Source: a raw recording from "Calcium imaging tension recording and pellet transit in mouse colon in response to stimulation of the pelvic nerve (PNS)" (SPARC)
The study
The authors excise the whole colon from adult mice, flush it, perfuse it with oxygenated Krebs-Ringer at 35 degrees, and stimulate the pelvic nerve to find how this affects colonic motility. They use calcium imaging, tension recording and pellet transit.

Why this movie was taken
It is one of many recordings of calcium and movement responses in the middle colon. Other movies image interstitial cells of Cajal or cholinergic neurons. Here GCaMP6f is in nitrergic (nNOS) myenteric neurons; grey is GCaMP, brighter when calcium rises. Widefield, single view; the file name reads 20X and M, probably a male. Stimulation is 20 Hz for 10 s; its onset is not stated and no clock is printed. There are 479 frames, each the mean of 5, about 0.25 s apart, for about 120 s if 0.05 in the file name means seconds per raw frame. Averaging blurs faster events. The scale is uncertain. Movement and bleaching are not corrected, so tissue shift or focus change can alter brightness. One contrast, gamma 0.8. The recording was not chosen for its content and may be uneventful.

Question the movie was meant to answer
Do calcium signals in nitrergic myenteric neurons, and the position of the tissue, change around pelvic nerve stimulation, and if so when and where?

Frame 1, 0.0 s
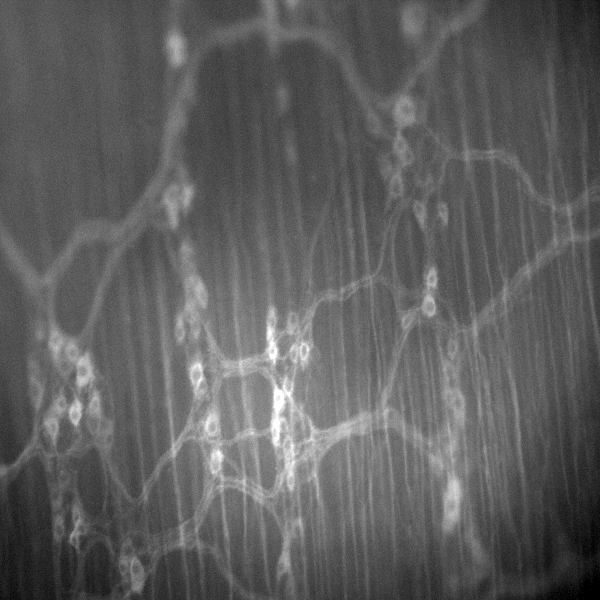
These are nitrergic neurons of the myenteric plexus, the nerve network between the colon's two muscle layers. Their cell bodies sit in ganglia, here elongated chains and clusters, many showing a bright cytoplasmic ring around a dimmer nucleus, as expected if GCaMP6f is largely kept out of the nucleus. Bundles of axons link the ganglia into a mesh. The many fine parallel fibres between them are probably nitrergic motor axons running along the circular muscle, which would make their direction the circumferential axis.

In the colon generally, many nNOS neurons are inhibitory motor neurons, whose nitric oxide relaxes muscle directly and through interstitial cells; others are descending interneurons. Pelvic axons carry parasympathetic drive that excites enteric neurons largely through nicotinic receptors. The 20 Hz train therefore asks whether this drive recruits the inhibitory neurons, raising their calcium as they fire, and whether the muscle then moves the plexus.

For now the network is seen at one instant, with no evidence of stimulation. Neurons in the central ganglion are brightest, but one frame cannot separate high calcium from strong GCaMP expression or overlapping cells. The upper-left ganglia and strands are blurred, probably lying outside the focal plane because the wall is not flat, so their brightness is less trustworthy.

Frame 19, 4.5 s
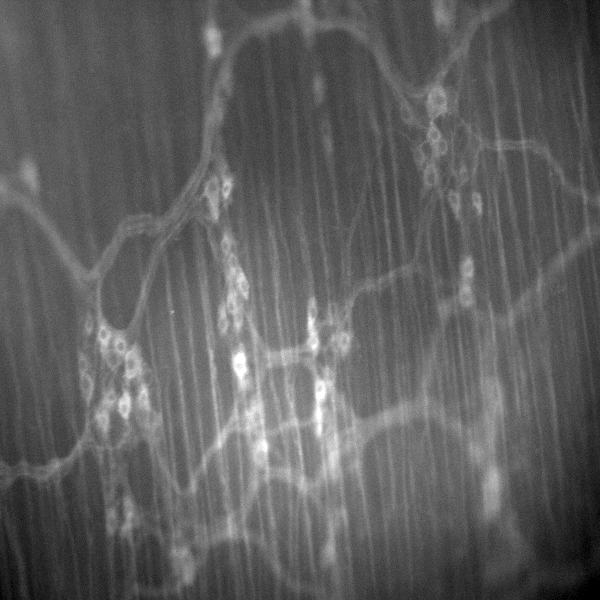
The muscle is already moving the plexus, and a few nitrergic neurons probably change calcium while it does. From the first second, ganglia, connecting strands and motor fibres travel together, mainly across the fibre direction and so probably along the gut's long axis. The shift is still under way at 4.5 s. Left ganglia travel farther than right ones, closing long-axis spacing by 3–5% while spacing along the fibres hardly changes; slight longitudinal shortening fits, and so does tilt. Longitudinal muscle contracting here, or pull from a contraction elsewhere, could produce this gradual slide; spontaneous activity and passive drift also fit, since stimulus onset is unknown.

The wall also tilts: left and upper-left neurons sharpen into distinct rings, supporting the earlier focus interpretation, while lower and right ganglia blur. Most brightness changes follow this exchange. Against their neighbours, however, the large neuron at the top of the upper-right ganglion and one at the upper-left strand junction dim by about a fifth, while the neuron just left of the central ganglion brightens by about 15% as its dark nucleus fills in. Firing that ends in the first two and begins in the third would do this, but changes this small could include defocus. Most neurons hold steady, so no rise crosses the whole network.

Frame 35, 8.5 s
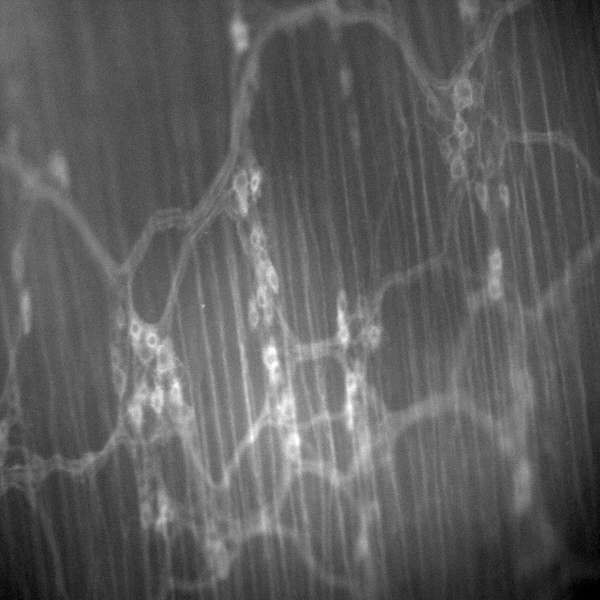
The wall is still sliding in the same direction, but in steps: the plexus slows, nearly stops at about 7.3–7.8 s, then moves off again by 8.5 s. Left and lower ganglia still travel farther than the upper-right ganglion, consistent with slight longitudinal shortening plus rotation. Resumed motion suggests intermittent muscle force more than steady passive drift, although contraction elsewhere could be pulling this segment.

Calcium probably rose briefly in several nitrergic neurons at once. Near 6 s the large upper-right neuron, the one at the upper-left strand junction and a lower left-ganglion neuron each brighten by about 15% against their neighbours, and most of that gain is lost by 8.5 s. The neuron just left of the central ganglion stays filled to about 5.8 s, then dims and regains its dark nucleus by 7.3 s. GCaMP6f could rise and decay like this around short spike bursts. A brief blur of the left and central ganglia at 5.8 s leaves some doubt there, but neighbours in the upper-right ganglion keep their rings. The rise is small and confined to a minority, so it need not mean pelvic recruitment: between colonic motor complexes, some nitrergic neurons show spontaneous transients (PMC4639702).

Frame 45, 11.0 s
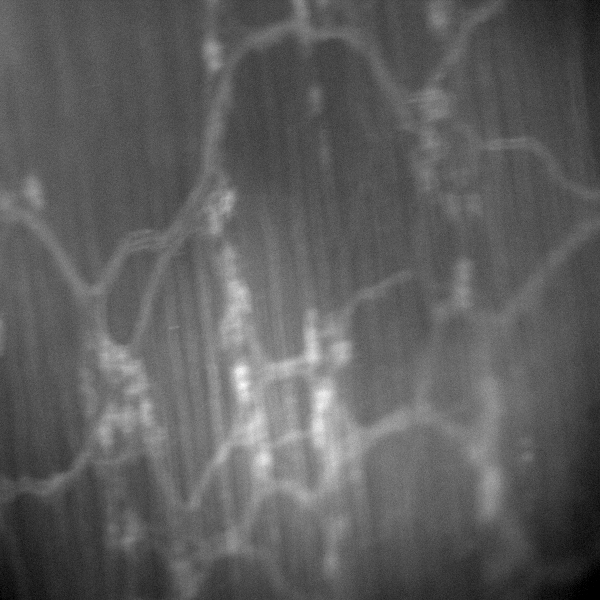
The slide ends and reverses. The nitrergic network creeps a little further the old way until about 9.3 s, turns by 9.8 s, then accelerates back along the presumed long axis, fastest from 10.3 to 11.0 s. It also swings along the motor-fibre axis, with left ganglia shifting more than right ones, so the wall rotates. Ganglion spacing barely changes, which favours this segment being carried by force from outside the view. Longitudinal muscle relaxing and contraction elsewhere both fit; simple elastic recoil should usually slow rather than accelerate.

Much of the loss of neuronal rings is motion smear, since fibres across the movement blur while strands lying along it stay crisp; focus probably shifts too. Filled-in nuclei therefore do not show a calcium rise. The neuron group just right of the central ganglion looks brighter at 10.5–11.0 s, but it is being carried toward the most strongly lit part of the field, and allowing for that its signal holds or falls. No nitrergic neuron clearly gains calcium, and the faster movement alone cannot mark stimulation.

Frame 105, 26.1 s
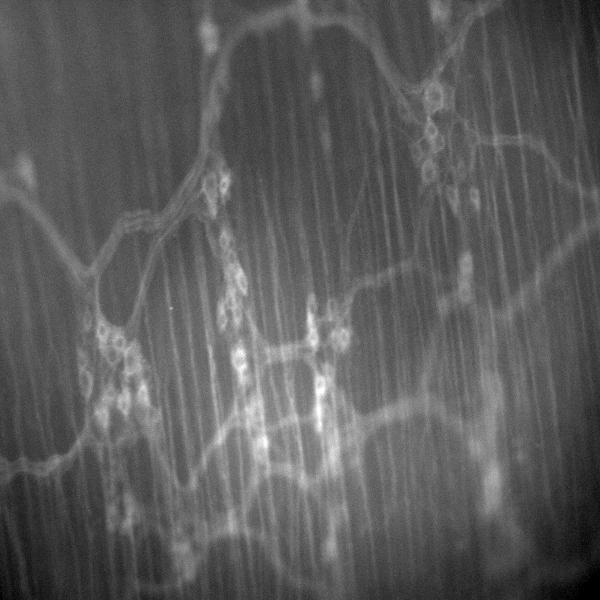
The muscle completes one large longitudinal excursion, then lets the wall return. The nitrergic plexus keeps moving in the reversed direction to its farthest point near 15 s, then turns back. The return comes in steps, quick to about 20 s, with pauses near 20–23 s and 25 s, and ends by 26.1 s near its 11.0 s position along the long axis. Steps suggest intermittent force more than smooth elastic recoil. Long-axis ganglion spacing is tightest near 12 s, opens by about 10% by 18 s and closes again by 26 s, while spacing along the fibres changes by no more than 2–3%. Longitudinal muscle in this segment therefore probably shortened, was stretched, then shortened again, although tilt of the wall could exaggerate this.

As the wall tilts, right-sided neurons sharpen around 16 s, and left ones by 21 s. The neurons just right of centre stay bright as distinct rings, which fits strong expression and sharp focus. Compared with their neighbours, the neurons show no rise that stands out from these focus changes, so pelvic recruitment is not evident here.

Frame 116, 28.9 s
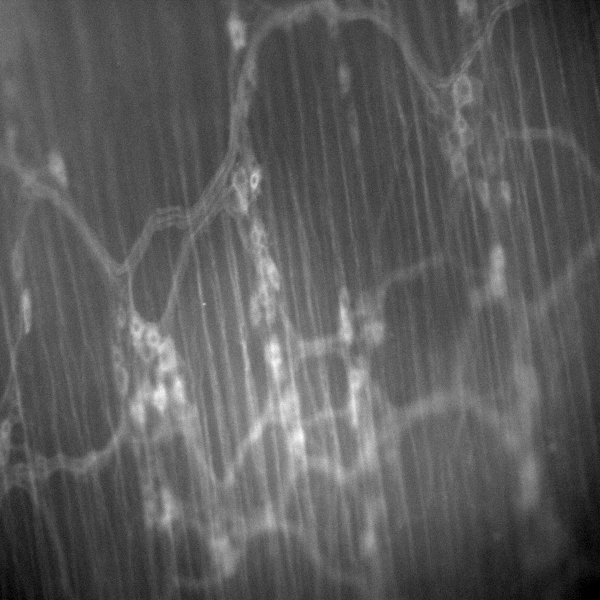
The muscle drives the nitrergic plexus along the presumed long axis again, in the direction of the first slide, so the near-stop at 26.1 s was a pause. The network moves steadily to about 27.9 s, then roughly 1.5 times faster. That renewed acceleration weakens elastic recoil alone as the cause of the earlier return; fresh muscle force, probably transmitted from outside this segment, fits better. The lower ganglia travel farther than the upper ones, while left and right ganglia at the same level keep their spacing, so the wall turns slightly with little local longitudinal shortening.

The wall tilts much as it did during the first slide: upper-left strands and a small neuron beside them sharpen, while right and lower ganglia blur. Several lower neurons in the left ganglion lose their dark nuclei and look brighter by 28.9 s, though rings higher in that ganglion persist. Local calcium rises are possible, but defocus or movement into brighter illumination could explain this. No shared rise indicates pelvic recruitment.

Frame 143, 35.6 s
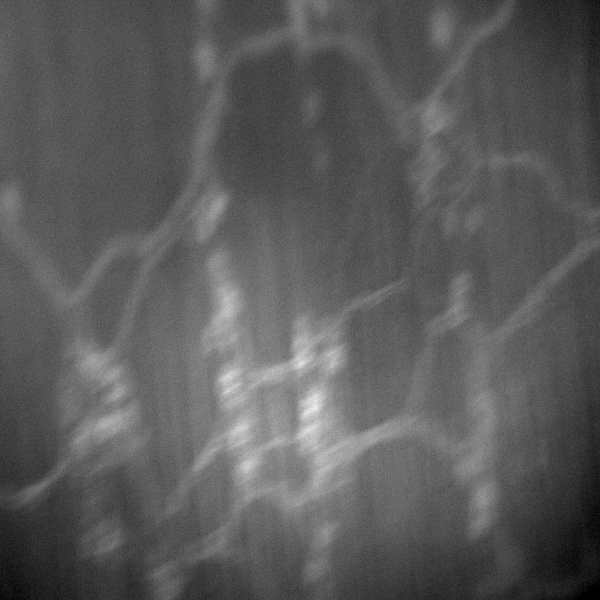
The wall rests for about three seconds, then strong muscle force pulls it away, probably the start of the evoked contraction. The last slide stops by about 30.1 s and the nitrergic plexus holds nearly still until 33.4 s. It then reverses and from 35 s moves several times faster along the presumed long axis and also along the motor fibres. Circular muscle may therefore contribute. Left ganglia travel farther than right ones, opening long-axis spacing by 3–8%, so the wall is being stretched toward a contraction outside the view. In five other recordings with the same stimulus settings, three from nitrergic neurons and two from other cells, movement likewise first surges at about 28–40 s. That shared timing favours a nerve-evoked response over a spontaneous one, although this movie marks no onset and the smaller 10.3–11.0 s reversal had a similar form.

Lower and right neurons regain crisp rings by 30.1 s, so most of the filling-in noted at 28.9 s was defocus. One lower neuron in the left ganglion stays filled and dims modestly, a possible calcium decay. No shared rise is evident through 34.6 s; by 35.6 s, smear along the oblique path makes calcium unreadable.

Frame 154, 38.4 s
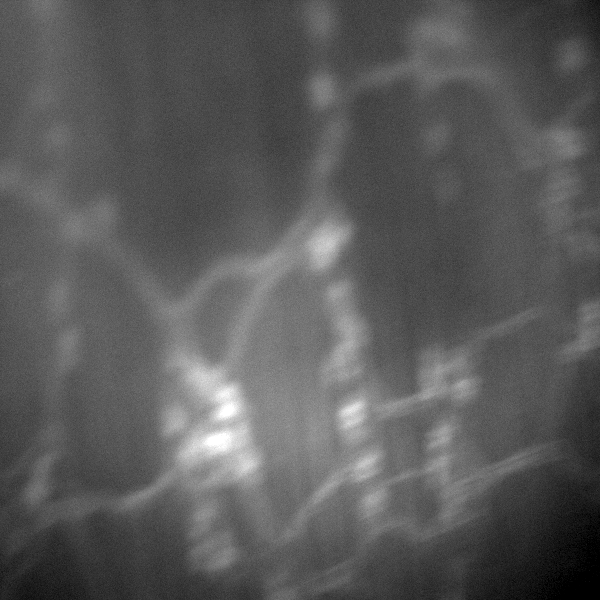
The muscle reverses the wall sharply, then sweeps it faster along the presumed long axis. The nitrergic plexus first travels obliquely; its long-axis motion stalls near 36.7 s while it keeps moving along the motor fibres, which become crisp. It turns by 37.2 s and runs the opposite long-axis way at increasing speed, crossing about a quarter of the view by 38.4 s and carrying new ganglia into view. Spacing between the left and central ganglia keeps widening, to about 10% more than just before the movement began, while spacing along the motor fibres barely changes. The segment is therefore transported and stretched along the gut, probably by contraction elsewhere, with little local circular shortening. Two rapid opposing movements suggest successive or alternating muscle forces, though rebound could contribute. Nerve-evoked and spontaneous contraction could both do this.

Left-ganglion neurons become the brightest by 38.4 s as they enter the brighter part of the field that the central ones leave. Illumination explains much of this, but some of them gain more than neighbours carried through the same light. Calcium is probably starting to rise in these few, although smear makes the onset uncertain.

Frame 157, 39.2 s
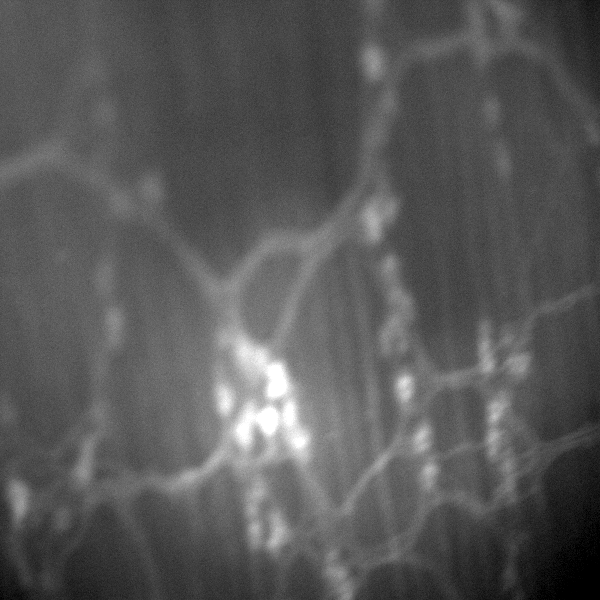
The long-axis sweep is running out of force just as a group of nitrergic neurons shows raised calcium. The plexus travels on in the same direction, but each step is shorter, so by 39.2 s it moves at roughly a third of its speed at 38.4–38.7 s. Central and right ganglia shift farther than left ones, and the gap between left and central ganglia is now about 15% wider than at rest before the movement. Fading muscle pull or rising tissue tension would both brake the wall. As smear falls, motor fibres reappear between the ganglia and another bright neuron enters view at the left edge.

In the left ganglion, several neurons are solid and very bright by 38.9–39.2 s. Allowing for the brighter light they have moved into, at least three stand about 1.7–1.9 times brighter than at rest, while others beside them, equally blurred and equally lit, have not changed. Defocus and illumination should affect them all, so calcium has most likely risen in a subset. Display saturation hides the true size of the rise. Pelvic input, directly or through interneurons, could drive it; stretch is an alternative.

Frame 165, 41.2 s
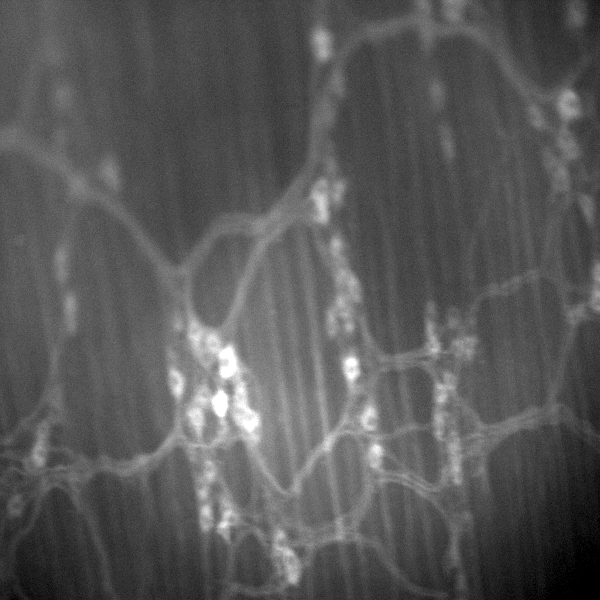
The wall brakes, turns and is carried back the other way along the presumed long axis while the calcium response of a nitrergic subset persists. The plexus edges to its limit by 39.4 s, reverses by 39.9 s and runs at its fastest by 40.4–40.9 s, slowing a little by 41.2 s. Right ganglia travel slightly farther than left ones, which begins to undo the stretch from the preceding sweep. That fits elastic recoil as the pull fades, but the acceleration after the turn suggests an opposing contraction helps, probably outside this segment.

As the ganglia settle into focus, many left-ganglion neurons regain dark nuclei and ordinary brightness, yet a few among them stay about 1.7 times brighter than at rest. The response is not confined to that ganglion: the neuron just left of the central ganglion is about 1.4 times brighter, one at the upper-left strand junction about 1.7 times, and the large neuron of the upper-right ganglion, returning into view, about twice. Neighbours of each do not share the rise. Better focus should have dimmed a defocus artefact, so raised calcium is the better reading. One lower left-ganglion neuron is saturated, so its change cannot be sized.

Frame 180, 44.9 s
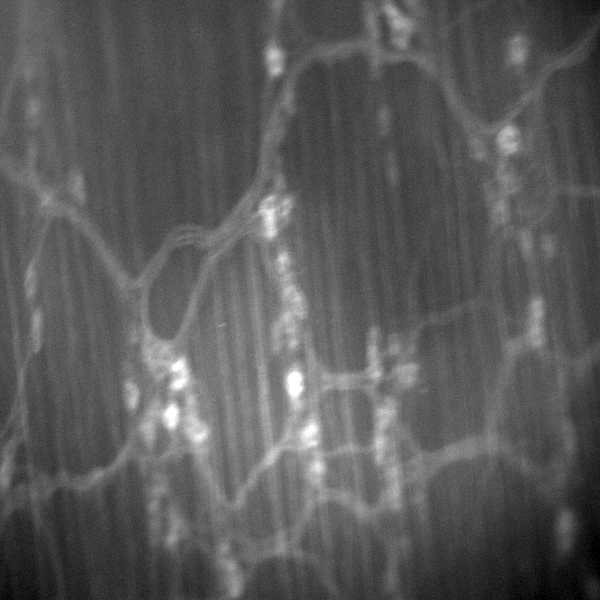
The calcium response of the nitrergic subset is now at its clearest, because the wall pauses in focus. The plexus keeps its direction along the presumed long axis, slows to a turn near 42.4 s, creeps back slightly by 43.7 s, then sets off again and is moving much faster by 44.9 s. Right ganglia travel farther than left ones, closing long-axis spacing by about 4%, while spacing along the motor fibres barely changes; longitudinal muscle here has probably shortened or recoiled from the earlier stretch, though tilt could contribute. The wall also starts to rotate and to drift along the fibres.

At 42.4–43.5 s, crisp rings show that focus is good, yet several neurons remain 1.4–2.3 times brighter than at rest: some in the left ganglion, the one left of the central ganglion with another below it, one at the upper-left strand junction and the large upper-right neuron. Each sits beside ringed neighbours that have not changed. Even where a responding neuron's nucleus is visible, its cytoplasm stays bright. In other colon recordings, some nitrergic neurons, likely interneurons, fire sustained trains from the onset of a motor complex while others fall quiet (PMC4639702). The same division is possible here.

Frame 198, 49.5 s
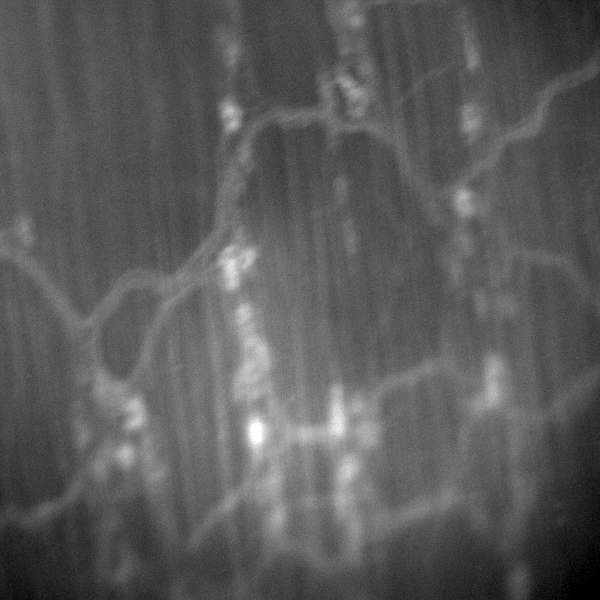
The muscle rocks the wall along the presumed long axis while a second, slower force carries it along the motor fibres, and the calcium response begins to break up. The nitrergic plexus moves toward the left-ganglion side until about 45.7 s, swings back by 47.2 s, pauses, then moves toward that side again, speeding up to 49.5 s. The fibre-axis drift, under way before 45 s, quickens throughout and has carried the plexus about an eighth of the view by 49.5 s. Long-axis spacing changes by only a few per cent, so the segment is mostly transported; right ganglia have drifted farther along the fibres than left ones, rotating it by about 7° from its resting orientation.

The responding neurons fall out of step. One at the left edge of the left ganglion, and one below the neuron left of the central ganglion, lose most of their extra brightness between 45 and 50 s. The neuron at the upper-left strand junction, the large upper-right one and an upper neuron of the left ganglion stay nearly twice as bright as at rest. The neuron left of the central ganglion stays solid and saturated even among crisp fibres at 45.7 s. Blur grows toward 49.5 s, but it should dim neighbours equally, so different durations of firing or calcium clearance fit better.

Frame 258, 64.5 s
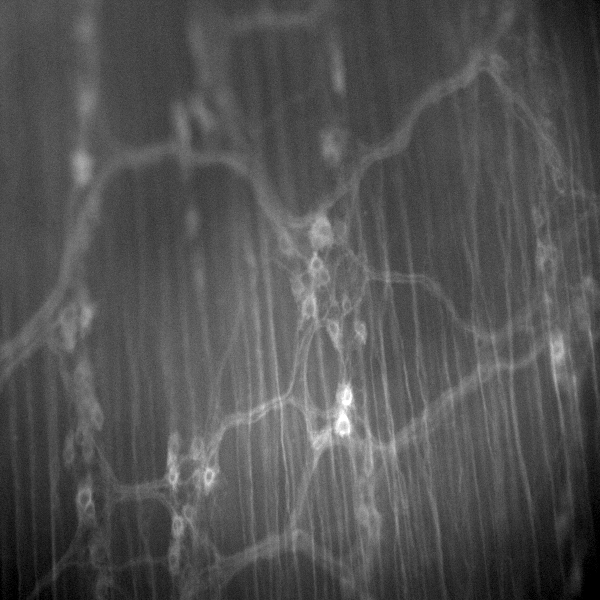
The muscle throws the wall about widely along both axes while calcium in the responding neurons decays. Toward the left-ganglion side, the plexus reaches a limit near 52.5 s, swings back by 56 s, eases toward that side again by 59 s, reverses, then makes its fast run at 61.5–64 s past its 52.5 s position, slowing by 64.5 s. The drift along the motor fibres continues meanwhile, peaking near 59 s at about 30% of the view from where it began, then drops back by roughly two fifths by 62.5 s and partly recovers. This long fibre-axis excursion suggests circular muscle acting somewhere along the segment.

Central and right ganglia end about 10% farther apart, most of it gained by 58 s, while spacing along the fibres barely grows. Longitudinal muscle here is probably being stretched by contraction elsewhere; flattening of a tilted wall would look similar.

The neuron at the upper-left strand junction loses most of its extra brightness by 53 s. The neuron that was solid at 49.5 s is a modest ring by 64.5 s, so its calcium has fallen too. The large upper-right neuron decays slowest, from twice to about 1.4 times its resting brightness. Two right-ganglion neurons now shine brightest among sharp neighbours, possibly a local rise, but they have moved into the strongest light.

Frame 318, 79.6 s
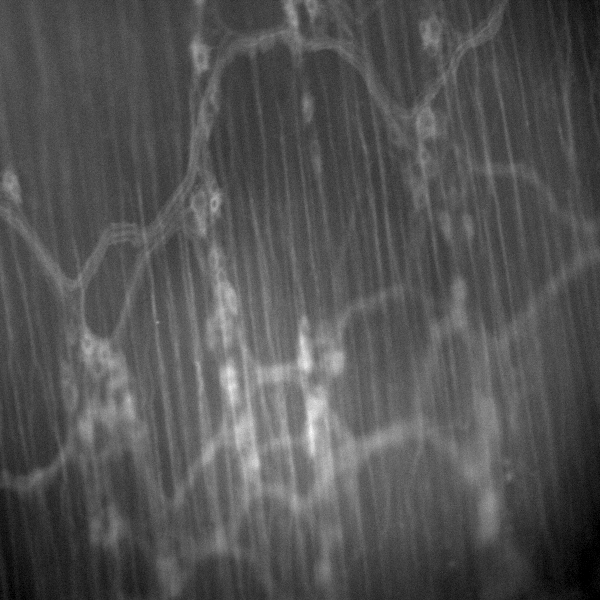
The stretched wall is released and carried back, and the last responding neuron returns to its resting brightness. The nitrergic plexus edges farther toward the left-ganglion side by 67.0 s, then nearly rests through 69.5 s. Its return starts along the motor fibres near 70 s and follows along the long axis from about 71.5 s, moving most between 72.1 and 74.6 s and slowing to 79.6 s. Long-axis ganglion spacing closes by 10–18%, undoing the earlier stretch. Elastic recoil as a distant contraction fades fits this slowing return, though active longitudinal shortening could contribute. The different start times suggest that the circular and longitudinal forces let go separately.

The wall also shifts in depth: upper-left neurons and axon bundles sharpen, while lower ganglia blur beneath still-crisp fibres. This supports those fibres being motor axons in the circular muscle, a different plane from the plexus.

The large upper-right neuron, still about 1.4 times brighter than at rest near 65 s, falls close to baseline by 72 s. The two bright right-ganglion neurons stay bright through 69.5 s, then dim; their calcium may have fallen, but refocusing and uneven illumination could explain it. No new shared rise appears, including in a ganglion newly carried into view.

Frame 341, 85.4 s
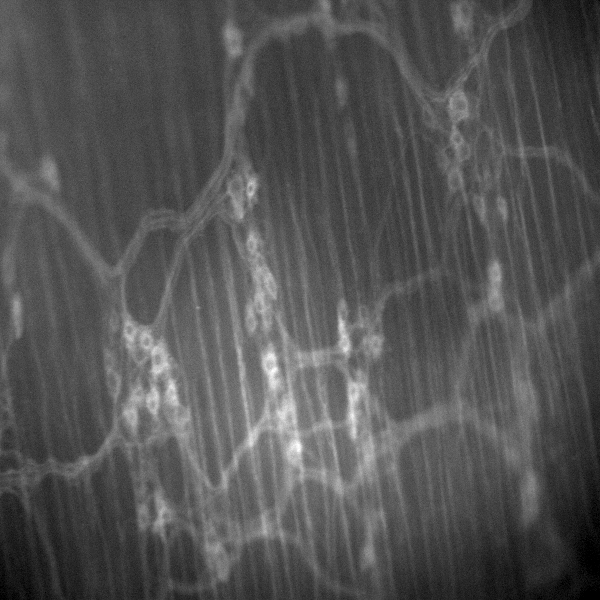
The wall nearly rests, then fresh muscle force probably carries it on in the direction it was returning at 79.6 s. The nitrergic plexus drifts slightly until 80.6 s, almost holds its long-axis position through 83.3 s, then moves quickly and fairly steadily to 85.4 s, bringing another ganglion into view behind the left one. This restart weakens elastic recoil alone as the force behind the return. Lower ganglia travel a little farther than upper ones and long-axis spacing closes only slightly, so the segment mostly rotates and is transported.

During the pause, neurons blur by 80.6 s while motor fibres stay clear, then nearly all lower and right neurons regain crisp rings by 82.3–83.3 s. The wall probably shifted in depth, although refocusing would look the same. Most brightening therefore reflects focus. One neuron low in the central ganglion stays solid and bright beside ringed neighbours, but without a clear rise and fall it does not establish calcium recruitment. No shared rise appears.

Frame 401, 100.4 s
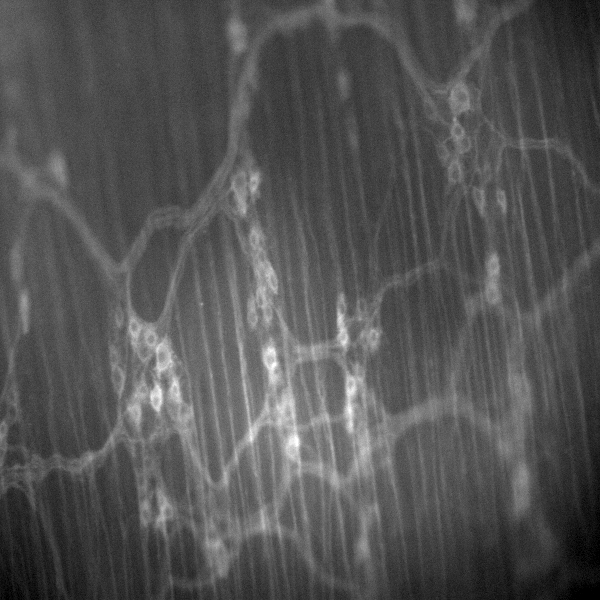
The muscle keeps rocking the wall, and the nitrergic plexus ends near its 85.4 s position. It moves a little farther from the left-ganglion side to about 86.7 s, lies toward that side near 91 s, swings back past its start by 95 s, then makes smaller, quicker rocks before easing back by 100.4 s. The intervals shorten from about eight seconds to about four. Left and central ganglia travel a little farther than the upper-right one. The outer ganglia end only 1–2% closer along the presumed long axis, with spacing along the fibres unchanged, so the segment is mostly carried. Intermittent spontaneous contraction, perhaps myogenic, could drive such small rhythmic movements without nerve input.

Neurons sharpen at 90.4 s, blur at 92.9 s and sharpen again by 95.4 s, so their brightness largely follows depth. The solid neuron low in the central ganglion becomes a ring by 97.9 s, so its filling at 85.4 s was mostly defocus. One lower left-ganglion neuron is bright at 95.4 s, but it dims and brightens with focus and scarcely exceeds its neighbours before 100 s. No shared rise shows recruitment of the network.

